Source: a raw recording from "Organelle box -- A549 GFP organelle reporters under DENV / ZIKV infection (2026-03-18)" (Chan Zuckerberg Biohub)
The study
Live A549 human lung adenocarcinoma cells, each well carrying one GFP-tagged organelle marker (MAP4, TOMM70, VPS35, ATG101, ATP1B3 or RAB11A), were imaged every 6 hours on a spinning-disk confocal in two uninfected replicate wells, one Dengue-infected well and one Zika-infected well. The collection allows organelle markers and cell appearance to be compared across conditions.

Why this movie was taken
It is one of 18 uninfected fields (wells A6 and B6) for this marker, to be compared with nine Dengue and nine Zika fields. It was not chosen for what it shows. Left panel: GFP-RAB11A, marking recycling endosomes, as a maximum projection that may not span the cells' whole depth, reduced in size and shown with gamma 0.7; the brightest parts can saturate. Right panel: label-free phase of the same field, one plane. Scale 0.353 µm per pixel. Only four frames, at 0, 6, 12 and 18 h after the first, so cells can move, divide or detach unseen between them. Contrast is fixed; bleaching, drift and focus are not corrected. No channel reports infection, and machine-predicted channels are not shown. Fields of one well may overlap and are not independent replicates.

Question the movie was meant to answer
Without virus, do the RAB11A signal and the cells' number, shape and arrangement change over 18 h, and if so how?

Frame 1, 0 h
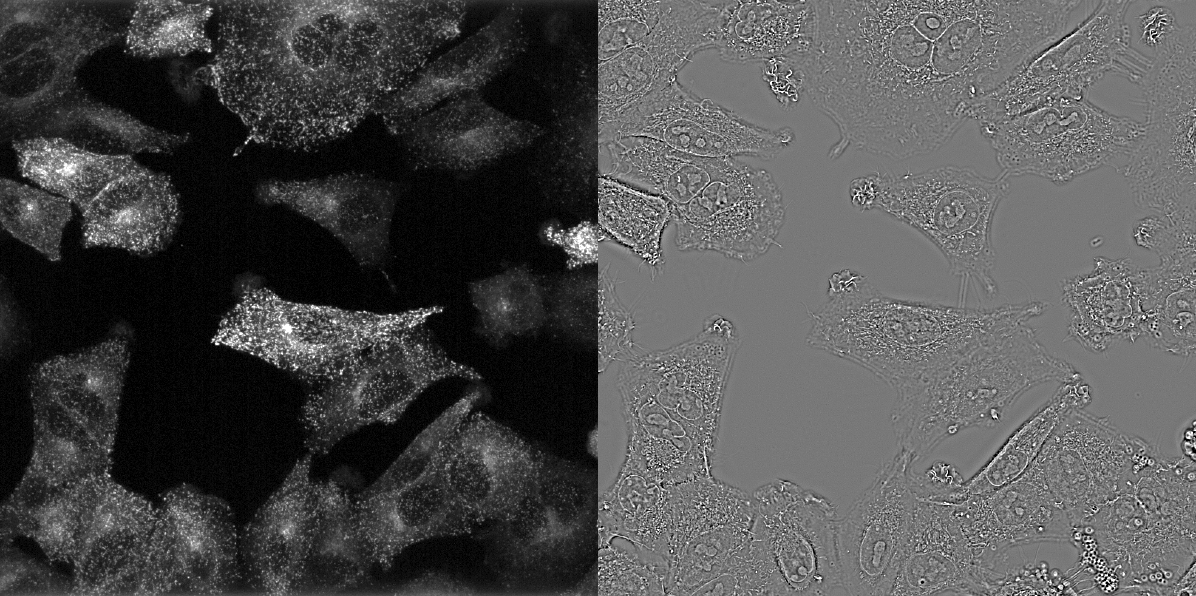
RAB11A is a small GTPase that, in its GTP-bound form, sits on recycling endosomes and recruits effectors and motors, so that internalised receptors, integrins and membrane return to the cell surface. In many cells these carriers move along microtubules between the periphery and a compartment near the centrosome. The A549 cells here show both pools: RAB11A puncta fill the cytoplasm out to the margins, and several cells add a compact bright focus beside the nucleus, most clearly the bright elongated cell at mid-field. That focus is probably the pericentriolar recycling compartment, though no centrosome marker confirms it. The nuclei largely exclude the marker.

Brightness differs strongly between neighbours, probably reflecting unequal expression of the tagged protein, with cell thickness and depth in the projection contributing.

The culture is subconfluent: flat, adherent cells form islands around open substrate, and phase shows intact nuclei with nucleoli. A very broad cell at the top appears to hold more than one nucleus. Thin tails and fibres at some margins, one carrying RAB11A, suggest adhesion left behind by retracting edges. Granular, rounded knobs at several cell tips could be blebbing protrusions or attached dying fragments.

The later frames test whether uninfected cells hold this organisation while they grow and migrate, setting the baseline for the virus wells.

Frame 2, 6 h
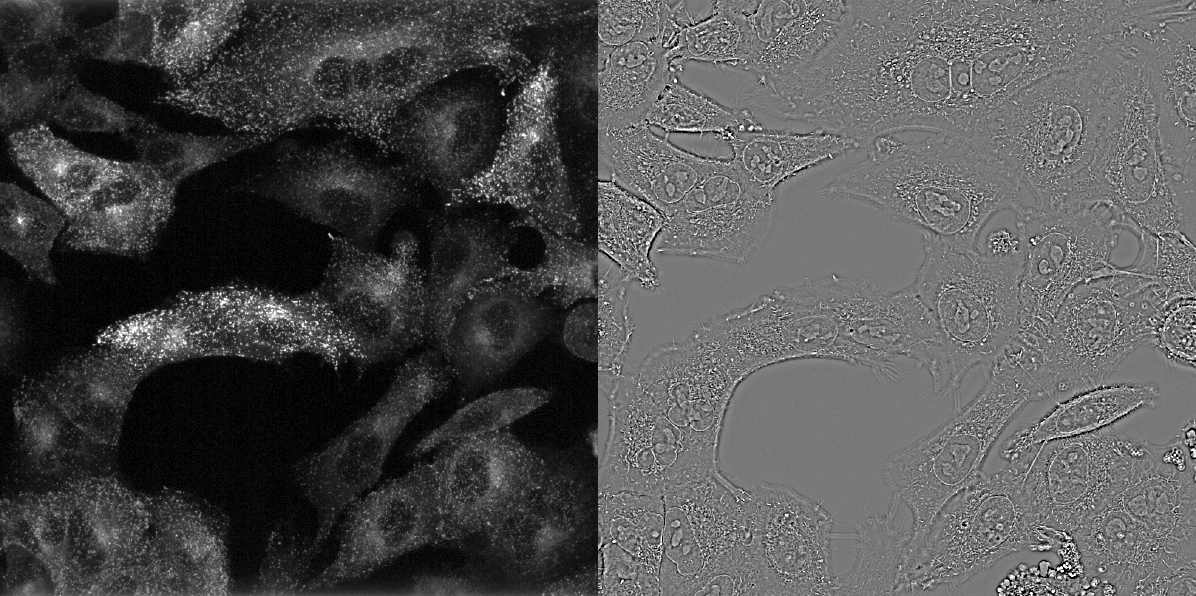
The uninfected cells are migrating and spreading rather than declining: open substrate shrinks by more than a third, cells now fill much of the right-hand space, and an arched bridge joins the left island to the right-hand group. The bridge's smooth, concave inner edge suggests a contractile actin bundle held between adhesions, and the fine fibres at its right end suggest a retracting margin.

RAB11A keeps both its peripheral puncta and its juxtanuclear pool. The brightest cytoplasm, probably descended from the bright mid-field cell, now has several broad clusters instead of one compact focus. Phase shows two nuclei there, where that cell had one, while its total RAB11A signal stays about the same. That favours an unseen division sharing the marker over arrival of a second bright cell, though overlap, saturation and bleaching weaken the comparison, and one binucleate cell remains possible.

At the right edge a cut-off cell has rounded up, its RAB11A diffuse with no nuclear hole, possibly in mitosis.

The broad upper cell has lengthened and holds two large nuclei with a smaller third body between them, which has its own nucleolus and excludes RAB11A, supporting multinucleation. Most rounded knobs have gone from the cell tips while healthy-looking spread cells remain, which favours transient ruffling or blebbing. The bead-like clusters at lower right, already there at 0 h, persist and surround a large blebbing body, so a few cells are probably dying.

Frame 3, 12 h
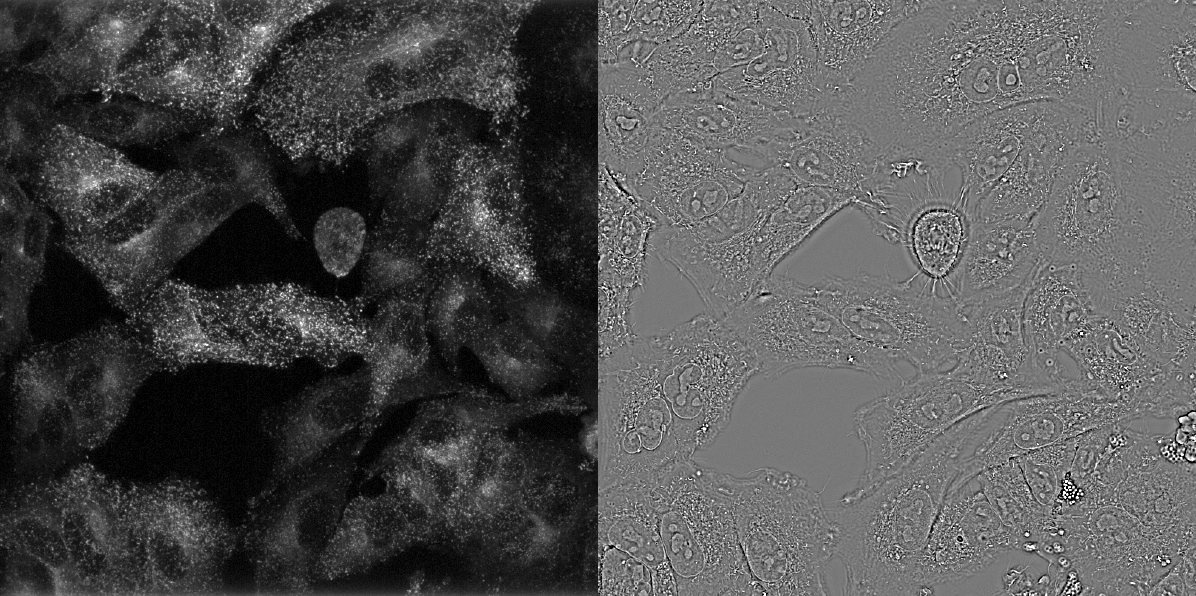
A cell at the edge of the central gap has rounded up to about 18 by 23 µm, most likely for mitosis. Retraction fibres radiate from it, marking where it was spread, and RAB11A fills its body as a diffuse, mottled signal without a nuclear hole. That fits nuclear-envelope breakdown and dispersal of the recycling compartment, although no chromosome plate is clear and detachment or early death could also round a cell. It probably comes from the spread cell just above, which is no longer there. The cell that was round at the right edge at 6 h has gone, and spread cells cover that place.

The neighbours keep migrating: cells from the left island now meet the bridge, splitting the open substrate into smaller pockets. In the bright bridge, RAB11A has regrouped into two pools, one on the outer side of each nucleus. A thin refractile line in phase follows the right-hand nucleus on the side facing its partner and runs on past it. This mirror arrangement is what two sister cells would show, each with its own recycling compartment, but the border is incomplete. The bright triangular cell on the right has reshaped, with RAB11A beside its nucleus and at its lower tip, perhaps supplying membrane there.

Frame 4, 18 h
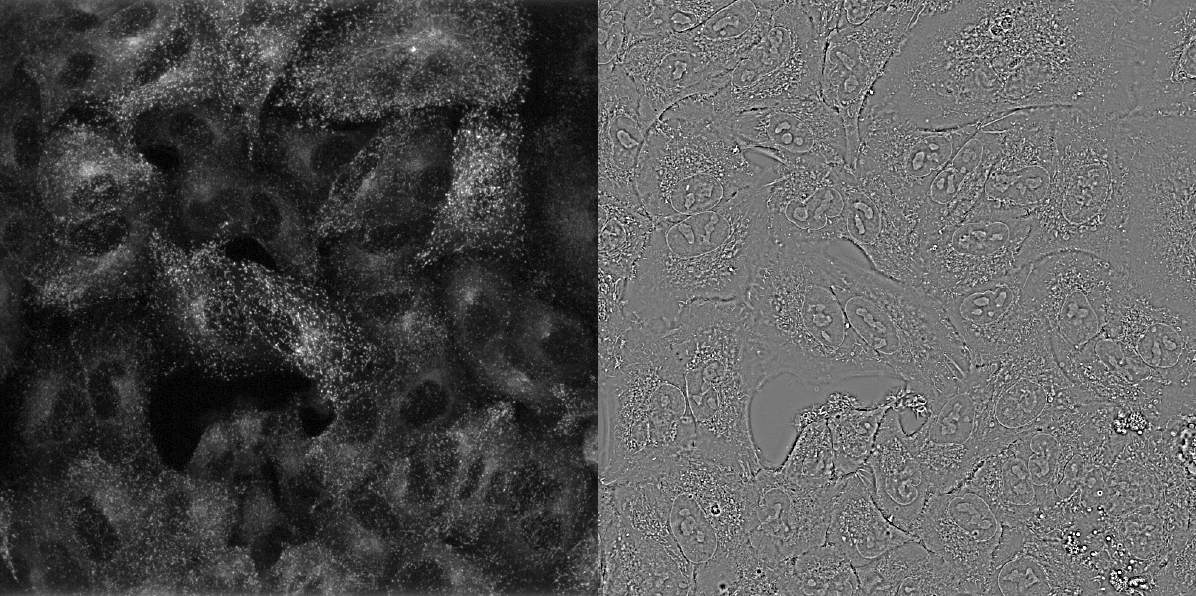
Over this interval the uninfected cells close most of the remaining open substrate, leaving only a few per cent, and form a nearly confluent sheet. The central gap shrinks to a slit above the bright bridge. The lower pocket narrows as cells advance from below, their thick, knobbly edges suggesting ruffling or blebbing.

The rounded cell has gone, leaving no corpse there, and flat cells with intact nuclei cover that area. Completed mitosis and respreading would fit, but no daughters can be assigned, and detachment remains possible.

In the bright bridge, the border between the two nuclei has sharpened into a clear boundary. Each nucleus still has its own RAB11A cluster on its outer side, and the right-hand one is brighter, which favours two neighbouring cells, probably sisters, over one binucleate cell. In the right-hand cell, short RAB11A streaks follow its long axis, probably recycling carriers along microtubules.

In the broad upper cell, the RAB11A pool beside the nuclei, visible in fainter form earlier, now has a brighter compact focus, with fine linear RAB11A tracks nearby. This looks like recycling membrane gathered near a microtubule-organising centre, though no centrosome marker confirms it.

So without virus, RAB11A keeps its punctate and juxtanuclear pools while cells rearrange and crowd, despite some persistent debris at lower right.

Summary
RAB11A marks recycling endosomes, which return internalised membrane, receptors and integrins to the cell surface. At 0 h, spread A549 cells carry RAB11A puncta out to their margins, and several have a denser pool beside the nucleus. Islands of cells lie around open substrate. By 6 h the cells have migrated and spread, a concave-edged bridge joins two groups, and the bright cytoplasm holds two nuclei where it probably had one. A rounded cell sits at the field's edge. At 12 h the open space is split into pockets, and another cell has rounded up on retraction fibres with diffuse, mottled RAB11A, most likely in mitosis. By 18 h it is gone without a corpse at that site, flat cells cover the area, and the field is nearly confluent.

Throughout, puncta persist while juxtanuclear pools vary between compact and clustered. Recycling could supply membrane and integrins to advancing edges; in A549 cells, depleting the RAB11 effector RCP reduced motility (PMC5739595). These frames show neither cargo nor transport, and six-hour gaps hide most steps.

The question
Partly answered. Cell arrangement clearly changes: open substrate falls from roughly 30% of the field at 0 h to about 20% at 6 h, 10–15% at 12 h and 1–4% at 18 h. Two other uninfected fields, one from each well, also close. Shapes change too, as tapered, isolated cells become flat, closely packed ones. By eye, about 30 nuclei at 0 h become about 50 at 18 h. Division probably contributes, but its share cannot be separated from migration into the field.

RAB11A keeps its basic punctate and juxtanuclear organisation in all frames, with variable clustering and persistent differences between cells. Mean RAB11A signal over the cells falls only by about 10%, but the brightest signal drops by about a third and the bright bridge dims. The other two uninfected fields also lose their brightest signal, so this is not a sign of infection; spreading, division, bleaching and focus could each explain it. Virus comparisons need all fields and wells, at matched cell density.

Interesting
1. The broad upper cell holds two large nuclei with a smaller third body beside or between them at 0, 6 and 12 h. At 6 h it is about 7 by 12 µm against 14 by 17 µm for a large nucleus, with an envelope, a nucleolus and no RAB11A inside. Micronuclei are usually defined as no more than a third of the main nucleus (PMC7072510), so this is more likely a small third nucleus, perhaps after failed cytokinesis or mis-segregation. I am fairly confident of multinucleation, less so of its origin. DNA and lamin labels with lineage imaging would test it. Another field of the same well also has a multinucleate cell, so this is not unique.

2. The bright mid-field cell probably divides between 0 and 6 h: two nuclei appear with little change in total RAB11A, each has its own outer RAB11A pool by 12 h, and a clear boundary separates them at 18 h. Each daughter would then have rebuilt a recycling compartment. Confidence is moderate, because mitosis was not seen. Imaging every few minutes with a histone and a centrosome marker would test it.

3. The rounded cell at 12 h has diffuse, mottled RAB11A instead of distinct puncta. Mitotic dispersal of recycling endosomes is plausible, but rounding, which stacks vesicles in projection, could also blur them, and a rounded cell in another field of this well keeps bright RAB11A puncta at its edge. Confidence is moderate for mitosis, low for dispersal. Time-lapse z-stacks with a histone marker would distinguish these.

